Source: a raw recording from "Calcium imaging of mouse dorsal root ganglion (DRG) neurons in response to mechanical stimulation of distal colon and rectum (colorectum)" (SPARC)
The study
The authors map which thoracolumbar and lumbosacral DRG neurons respond to mechanical (distension, mucosal shear) and chemical stimuli applied to the attached colorectum, ex vivo in 32–34°C Krebs solution.

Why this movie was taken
It is one of many recordings made to characterise colorectal afferents and their locations. It shows the L6 DRG of a male mouse (23.8 weeks, saline group). VGLUT2 sensory neurons express GCaMP6f (brighter when calcium rises); widefield. The stimulus, inferred from the file name, is probably graded distension (steps from 15 to 60 mmHg); onset times are not recorded. Top: fluorescence as deposited, reduced in size. Bottom: same field, aligned, each spot's rise over its baseline relative to its surroundings (black none, white 5%), lightly smoothed in space and time. It hides field-wide changes; focus shifts, movement or drifting debris can light it up, and rings or crescents during shifts are probably dust. 175 frames over about 35 s (timing from this mouse's other recordings), one kept in 12, so brief events can be missed. Scale not recorded. Only a small share of a ganglion's neurons serve the colon; the recording was not chosen for its content and may be uneventful.

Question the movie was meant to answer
Do any neurons in this ganglion change their calcium signal during the recording, and if so where, when and for how long?

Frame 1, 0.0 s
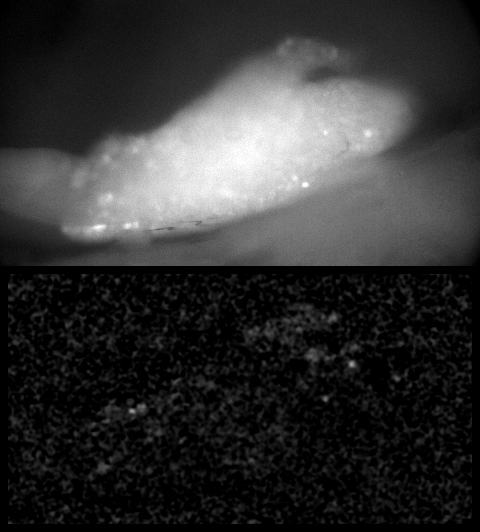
The L6 dorsal root ganglion holds the cell bodies of sensory neurons, each sending one axon branch out to the body and another into the spinal cord. A small share of them end in the colorectal wall. When the wall is stretched, mechanically gated channels in those endings depolarise them and spikes travel to the ganglion; where they invade the soma, voltage-gated calcium channels open and GCaMP6f brightens. In other recordings from these somata the signal usually returns to baseline within one to two seconds of a spike and sums when spikes come faster (PMC6513768), so sustained firing should hold it up. Graded distension, the probable stimulus, would test which neurons respond and at what threshold.

At the start the ganglion appears largely at rest. Individual somata stand out mainly near its margins, while in the thick middle, light from overlapping cells and fibres merges into a haze that could hide responders. A few very bright cells along the lower edge show no matching rise, so their brightness probably reflects high indicator content or standing calcium, not firing. Faint spots above baseline lie on the upper margin near the tapering end and in the opposite, rounded end. These could be slight spontaneous activity, but a small focus difference is equally plausible; one frame cannot separate them.

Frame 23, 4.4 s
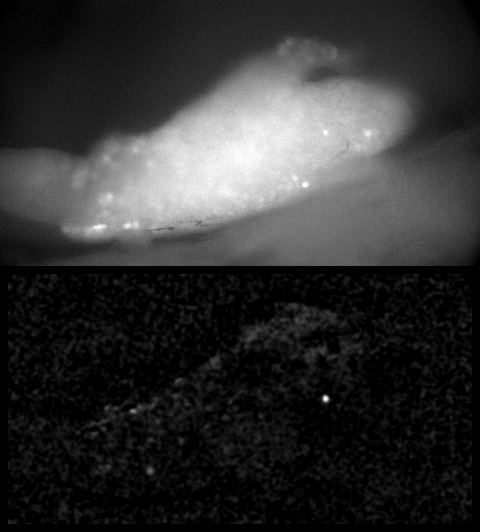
Two neurons now raise their calcium on separate schedules, while a third lets it go. In the tapering half, near the lower margin, a soma barely distinct from the haze emerges by about 1.0 s, is strongest around 2.2–2.8 s and at 4.4 s still keeps about half of its rise. Calcium from one short burst should be nearly cleared by then, so the burst was probably followed by slower continued firing. In the rounded end, a small bright soma, already raised to about 40% of its maximum at the start, climbs from about 2.4 s and levels off by 4.4 s. This slow ramp probably reflects calcium accumulating during continued or quickening firing, although slow release from internal stores is possible. A soma just inside the upper margin, toward the tip, starts raised and reaches baseline by about 2 s after a second small rise, so it was probably ending a discharge begun earlier.

An equally bright neighbour in the rounded end stays flat, so a local focus change is unlikely. Whether any of these cells serves the colon, or is firing spontaneously, cannot be told without the stimulus onset. The upper-margin signal noted earlier persists unchanged while the tissue hardly moves, which favours a standing brightness difference at the edge over activity.

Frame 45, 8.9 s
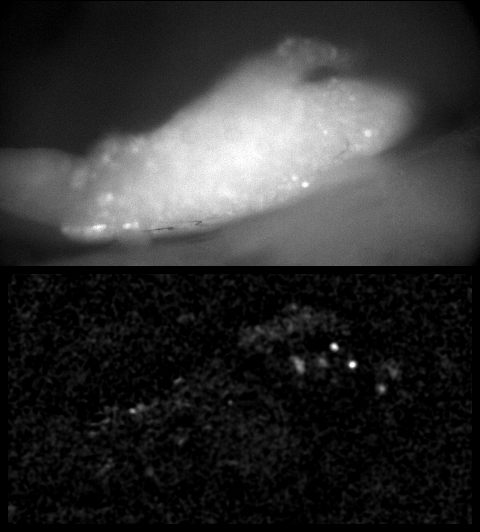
A group of at least seven neurons in the rounded end now raises its calcium almost together, which points to a shared drive. Nearly all were quiet at 5.8 s. By 6.6 s an elongated patch, perhaps two touching somata, is strongest, with several smaller cells beside it; others nearer the tip follow by 7.4 s. The ganglion is displaced very slightly at about 5.8 s, just before the first rise at about 6.1 s, as a distension step pulling on the nerve might do. That makes a step reaching threshold a plausible cause, though the movement itself could also excite the cells.

Their courses then diverge. The patch dims after 6.6 s but persists, one soma has gone by 8.9 s, and two near the upper margin are brightest at 8.3–8.9 s. This could reflect different thresholds and adaptation. Defocus cannot explain it, because the bright neighbour and other steady cells keep their brightness and sharpness.

The earlier small soma holds its plateau until 5.8 s, then declines to baseline by about 9 s while the group fires, so its firing probably stopped. The tapering-half soma does not simply decay: its calcium, down to half at 4.6 s, climbs again to a second, lower peak near 7.3 s and then falls, which suggests renewed firing.

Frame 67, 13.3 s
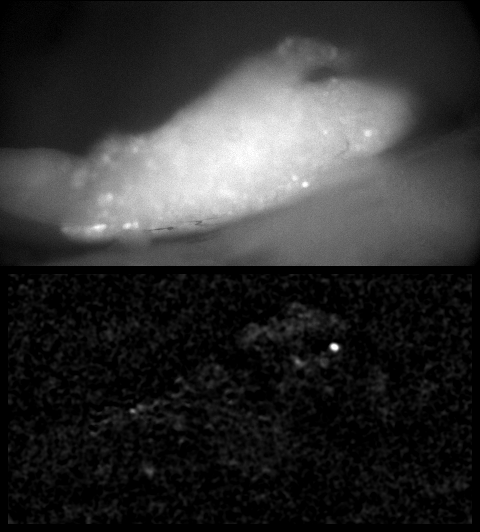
The shared drive on the rounded-end group lapses and then partly returns. The soma nearest the upper margin strengthens to about 10.3 s, while its partner toward the tip fades steadily, consistent with faster adaptation. The elongated patch briefly recovers at 9.7 s, so its activity was not a simple decay. Between 10.3 and 11.1 s the patch and tip cells drop out almost together, and by 11.9 s the upper soma keeps only about a quarter of its signal. The tissue makes a tiny displacement at 10.3–10.7 s, just as the fall begins, so release of a distension step is a plausible cause. Blur is not: steady somata keep their brightness and sharpness through the fall, while the upper soma loses most of a rise of about 20%.

A second displacement comes at 12.5 s, and the upper soma rebounds at once, reaching full strength by 12.9–13.3 s. Faint signals return in and beside the patch, and the tapering-half soma near the lower margin begins to rise again from about 12.9 s. The pairing of movement and rebound favours renewed stimulation that only the most sensitive cell answers strongly, over a burst arising on its own, although onset times are not recorded. The tapering-half soma had also been active outside the group response, so its return may be independent.

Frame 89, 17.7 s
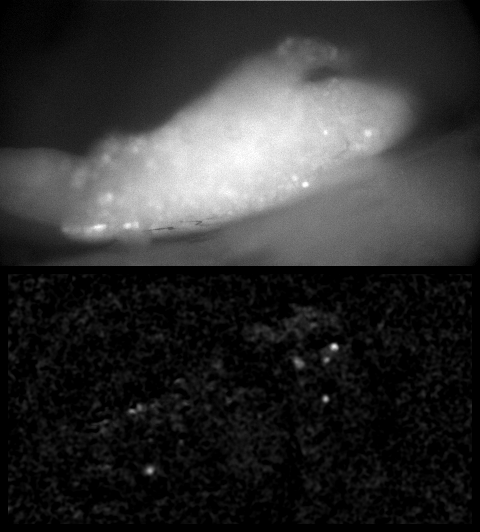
Several neurons now fire together, with one holding a long discharge. The soma nearest the upper margin stays strongly raised from 13.3 to about 17.3 s and clearly dims by 17.7 s. That is too long for calcium from one brief burst to linger, so its rebound was probably sustained firing. Its decline follows a small tissue displacement at 16.9–17.3 s, some 4.5 s after the one at 12.5 s, as would happen if a distension step had been applied and then released. Steps of 5 s were used in earlier work on this preparation (PMC6513768). The elongated patch stays modestly active throughout, a tip cell rises weakly between about 15 and 17.3 s, and a small soma between patch and upper soma strengthens after about 15.7 s.

Other cells ignore this timing. In the tapering half, the earlier burst cell is already rising at 13.3 s, is strong to about 17 s and is still raised at 17.7 s. The small soma that ramped early returns from about 15.7 s and is brightest at 17.7 s, just as the upper soma dims, its firing probably resumed.

The first set fits cells of different sensitivity under one renewed stimulus; the second fits independent spontaneous firing better. The flat bright cells elsewhere argue against a general rise, and their unchanged sharpness argues against a focus change.

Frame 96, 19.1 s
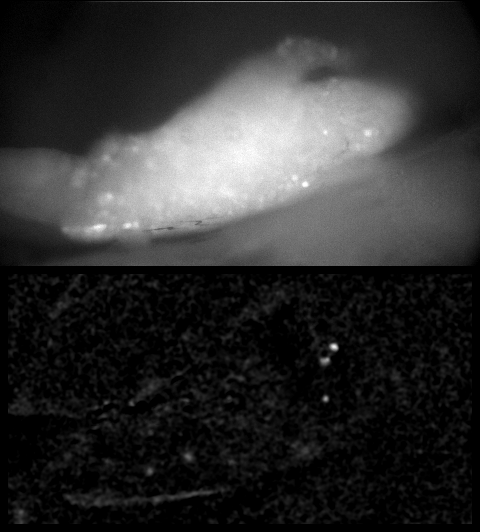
As one shared response ends, another begins, while neurons a few cell widths apart still move in opposite directions. The soma nearest the upper margin loses nearly all its signal by 18.5 s, then climbs again from 18.7 s and is strong by 19.1 s. The fall takes about 1.2 s, in keeping with the one to two seconds GCaMP6f usually needs to recover in these somata, so spikes probably stopped near 17.3 s. The restart coincides with a tissue displacement at 18.7–18.9 s, which suggests a new stimulus more than intrinsic bursting. The small soma beside it strengthens to about 18.5 s and stays raised, while the elongated patch holds until about 18.5 s and is gone by 19.1 s. The early-ramping soma stays raised, dimming slightly.

In the tapering half, the burst cell fades gradually as a compact neighbour, quiet before, appears at 18.5 s and persists, possibly a newly recruited neuron.

Streaks along the lower margin and adjoining nerve show that the tissue shifted. That could contribute to the faint new cell's appearance, and it makes the diffuse glow near the lower margin of the rounded half doubtful, but it cannot explain the upper soma, whose fall began before the shift and whose changes far exceed those of steady cells.

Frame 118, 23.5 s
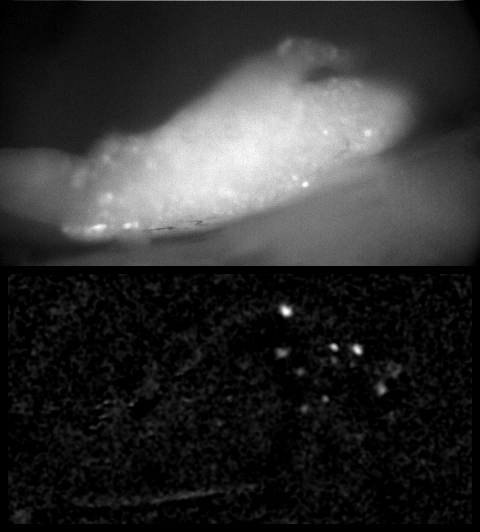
The rounded-end neurons are recruited together again, but in sequence rather than at once, as would happen if a rising stimulus crossed one threshold after another. A cell near the tip begins to climb at about 19.1 s, and one beside the upper margin is faint from about 20 s and strong by 22.7 s. A soma below the small protruding lobe rises from about 20.9 s and peaks around 22.1–22.7 s. A cell in the lobe itself, silent at 22.1 s, is the strongest by 23.5 s. The sequence starts with the displacement at 18.7–18.9 s, so renewed or increasing distension is a plausible cause, but unproven. The two cells in and below the lobe had given no clear signal until now, which suggests higher thresholds or slower recruitment.

The soma nearest the upper margin fades by 22.1 s, fires anew by 22.7 s and is dimming slightly again. Its small neighbour, lost by 20.5 s, hardly returns, so the drive is selective. The early-ramping soma also lapses and weakly recovers.

Both tapering-half cells fall silent by about 20.5 s while the movement streaks persist, so the compact neighbour's faint signal was probably a brief discharge. Tissue shift could distort the lobe's edge, but poorly explains several compact, separately timed rises.

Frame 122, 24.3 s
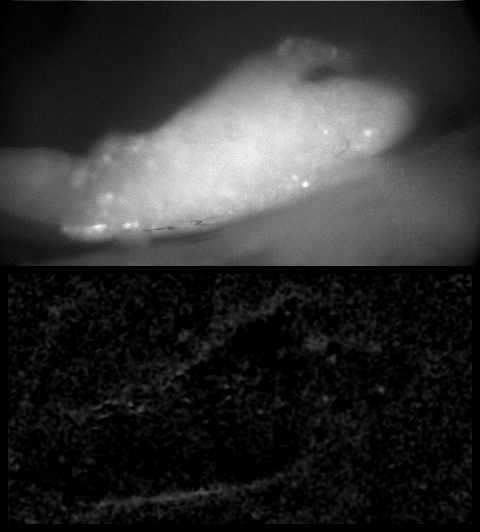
The rounded-end neurons recruited in sequence now lose their calcium signals almost together, as expected if a shared drive ended and each soma cleared its calcium. The lobe cell, strongest at 23.5 s, and the bright soma beside the upper margin drop steeply by 23.9 s, halving in about 0.4 s, and are nearly gone by 24.3 s. The soma nearest the upper margin falls with them. The tip cell and a small soma just inside the upper margin fade more slowly, leaving faint signals that suggest slower clearance or a few last spikes. No new cell is recruited.

Release of a distension step could explain this staggered onset and joint offset, much as in the fall at 10.3–11.1 s. Both falls coincide with a small displacement of the ganglion; this one, at 23.6–23.8 s, comes about 5 s after the shift at 18.7–18.9 s. The margins glow, a dark area deepens beneath the lobe and the thick middle dims by about 4%. But steady somata, including those in the lobe, keep their brightness and nearly all their sharpness, while the lobe cell loses a rise of about 15%. Blur can therefore account for little of the loss, and the movement is more likely another consequence of the same release.

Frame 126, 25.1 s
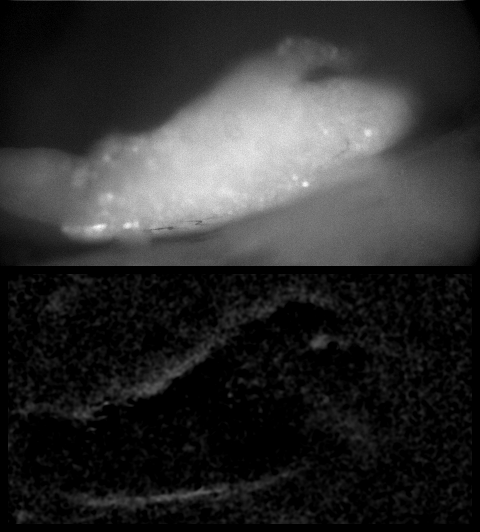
The rounded-end group finishes clearing its calcium, and no new cell is recruited. The soma just inside the upper margin fades by about 24.7 s, and the faint signal in the tip cell is nearly lost by about the same time. This disappearance within about a second favours leftover calcium being pumped out after the last spikes over continued firing. A small bright soma deeper in the rounded end, the early-ramping one, behaves differently: it weakens but keeps a faint rise at 25.1 s, so its slow activity seems independent of the group's drive.

What grows instead is movement. A continuous band strengthens along the upper margin as the tissue just inside it darkens, and the lower margin stays lit, as expected if the ganglion shifts or tilts slightly. The thick middle has dimmed by about 5% since 23.5 s. The glow beneath the lobe, which brightens slightly, lies in the dim cleft between lobe and body, so it is probably light spilling into the gap and not a soma. Steady cells remain nearly as sharp as before, so strong firing would still be seen, although weak firing could be hidden under the changing background.

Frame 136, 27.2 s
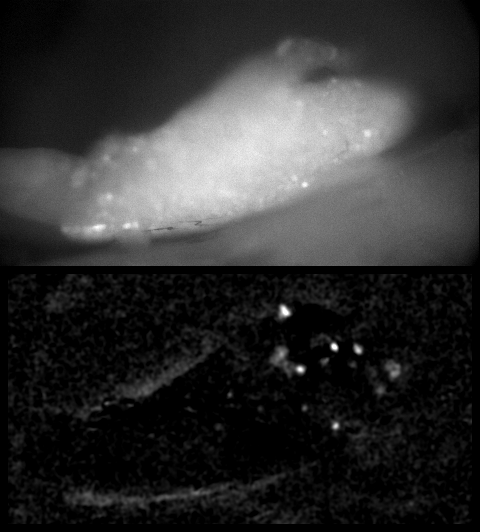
At least six neurons in the rounded end regain raised calcium almost together, as a renewed or stronger shared drive, such as a higher distension step, would produce. The largest displacement so far comes at 25.2–25.4 s, and by 25.5 s the lobe cell, a soma where the elongated patch lay, the bright one beside the upper margin, a cell near the tip and a diffuse patch just below the lobe have all begun to rise. Most strengthen or hold to 27.2 s, suggesting sustained firing over one brief burst, while the soma beside the upper margin peaks near 26.1 s and dims slightly, perhaps adapting.

Others join later. The soma nearest the upper margin, which fired strongly in each earlier response, is faint at 26.1 s and strong by 26.6 s. A soma toward the lower margin, with no clear response before, climbs steadily. The tip cell that led the recruitment after 19 s is still faint at 27.2 s, although its neighbour answered early. New recruitment fits a higher stimulus, but the late return of the most reliable cell shows that order of onset is not simply order of threshold. The tapering half shows no comparable response.

Steady somata look about as sharp as at 25.1 s, so refocusing is unlikely to have produced the abrupt return. Movement could instead mark the onset of the stimulus.

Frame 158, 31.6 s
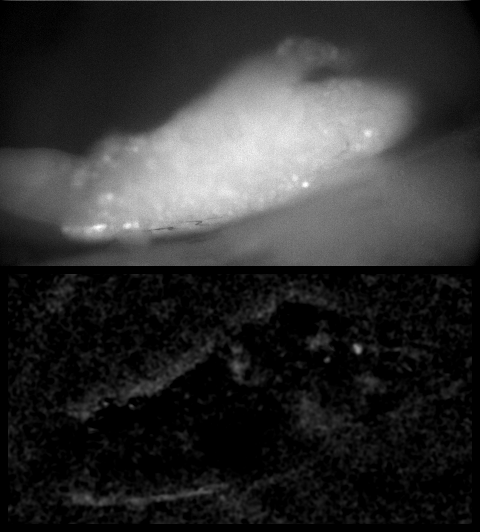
The rounded-end neurons sustain their discharge for several seconds, then most lose calcium together, which suggests cells adapting at different rates before a shared drive ends. The soma where the elongated patch lay fades first, from 27.4 to about 28.8 s, and the one toward the lower margin weakens by about 28.6 s. The bright soma beside the upper margin also keeps dimming to about 28.6 s, consistent with adaptation. The lobe cell holds until about 29.4 s and the soma nearest the upper margin until 30.2 s, too long for one brief burst.

Recruitment continues meanwhile: the tip cell peaks around 29.2–30.0 s, its inner neighbour near the upper margin near 29.8 s, and a cell or small cluster toward the ganglion's middle appears by 28.6 s, is strongest near 29.4 s and leaves a faint signal. The patch soma fires again briefly, peaking near 30.0 s.

From 30.2 s, as the tissue shifts, the upper soma, tip cell and patch below the lobe fall together, and the lobe cell completes its decline; nearly all are gone by 31.6 s. The 5 s between this shift and the one at 25.2 s again suits a distension step and its release. The dimming soma beside the upper margin instead recovers partly from 30.2 s, so some firing probably persists. A broad haze spreads below, but steady cells lose only about 5% of their contrast, too little to explain the joint fall.

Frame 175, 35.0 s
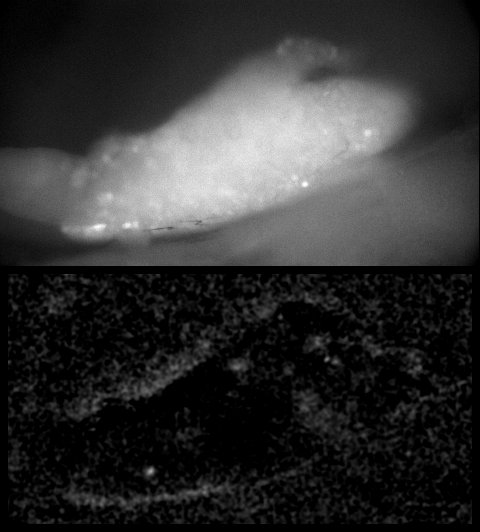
The shared drive on the rounded-end group does not return before the recording ends, leaving single neurons to fire on their own schedules. The lobe cell and its former partners stay near baseline. The soma beside the upper margin dims by 32.2 s and is lost by about 33.4 s, so its partial recovery was short-lived.

Meanwhile a small soma deeper in the rounded end appears at 32.8 s and is gone by 34.4 s, consistent with a brief burst and clearance. In the tapering half, the soma near the lower margin that was first to burst in this recording rises again from about 32.6 s and is still rising at 35.0 s, which suggests continued firing. Its earlier spells also ignored the group's timing, so it is probably spontaneously active or serves another input. In the mid-ganglion cluster the cell nearer the margin fades by 33.8 s, while its inner neighbour keeps a modest signal to the end, so these are probably two cells.

This scatter suits spontaneous activity or afterdischarge better than a common stimulus, though without onset times colonic input remains unproven. The margins and lower haze stay lit, so displaced or slightly blurred tissue could still hide weak responders; the crescent at the tip is probably movement.

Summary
Sensory neurons in the L6 DRG carry signals from the body to the spinal cord. When spikes invade a soma, calcium enters and GCaMP6f brightens, so each local rise is an indirect report of firing. Two somata were active on their own early: a tapering-half cell from about 1 to 9 s, with two peaks, and a small rounded-end cell that plateaued until about 5.8 s. A rounded-end group then responded in four spells of roughly 5 s, each starting and ending near a tiny tissue displacement: about 6–11 s, with at least seven cells; 12.5–18 s, dominated by one soma near the upper margin; 19–24 s, recruited in sequence; and 25.3–31 s, the largest. The upper-margin soma joined all four, two cells in and below a small lobe only the last two, and one toward the lower margin only the last. Scattered single cells were active to the end. This pattern fits four distension steps sampled by neurons of different sensitivity, but the pressure was not recorded.

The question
Yes, in most respects. Compact somata, mostly in the rounded end and its small lobe, clearly change calcium, for about a second to several seconds. The upper-margin soma rises by up to about 20% and the lobe cell by about 15%, while steady somata change by only 1–2%. The clearest frames are the single strong soma at 13.3 s and the group at 23.5 s, set against 0.0 s, when only faint spots are present. In the tapering half, a soma near the lower margin is raised at 35.0 s, where a faint signal lay at 13.3 s. Blur does not explain the joint falls, because steady cells stay nearly as sharp. The number of responders remains uncertain, because the haze masks the middle. Without stimulus times, no response can be firmly assigned to the colon.

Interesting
1. Four spells of shared activity match the four 5 s distension steps used in earlier work on this preparation (PMC6513768), and small displacements of under a pixel bracket each one. I am fairly sure of the match and moderately sure that distension caused it; movement could also excite axons directly. Logged pressure, and moving the ganglion without distending the colon, would separate these.

2. Cells joined different spells. If pressure rose from step to step, the upper-margin soma behaves like a low-threshold afferent and the lobe cells like high-threshold ones, but some cells skipped a middle spell, so the order is not clean. Repeating steps in random order, with single-fibre recording, would test it. The clustering in the rounded end could reflect a shared target: high-threshold afferents cluster caudally in L6 in other work (PMC6513768), but which end is caudal here is not recorded. Retrograde tracing from the colorectum would help.

3. The tapering-half soma and the early-ramping soma ignored the four spells. The first was also active before any displacement in a shear recording of the same plane, so spontaneous firing or input from another organ is likely. Cutting the peripheral nerve would show whether the activity arises in the ganglion.

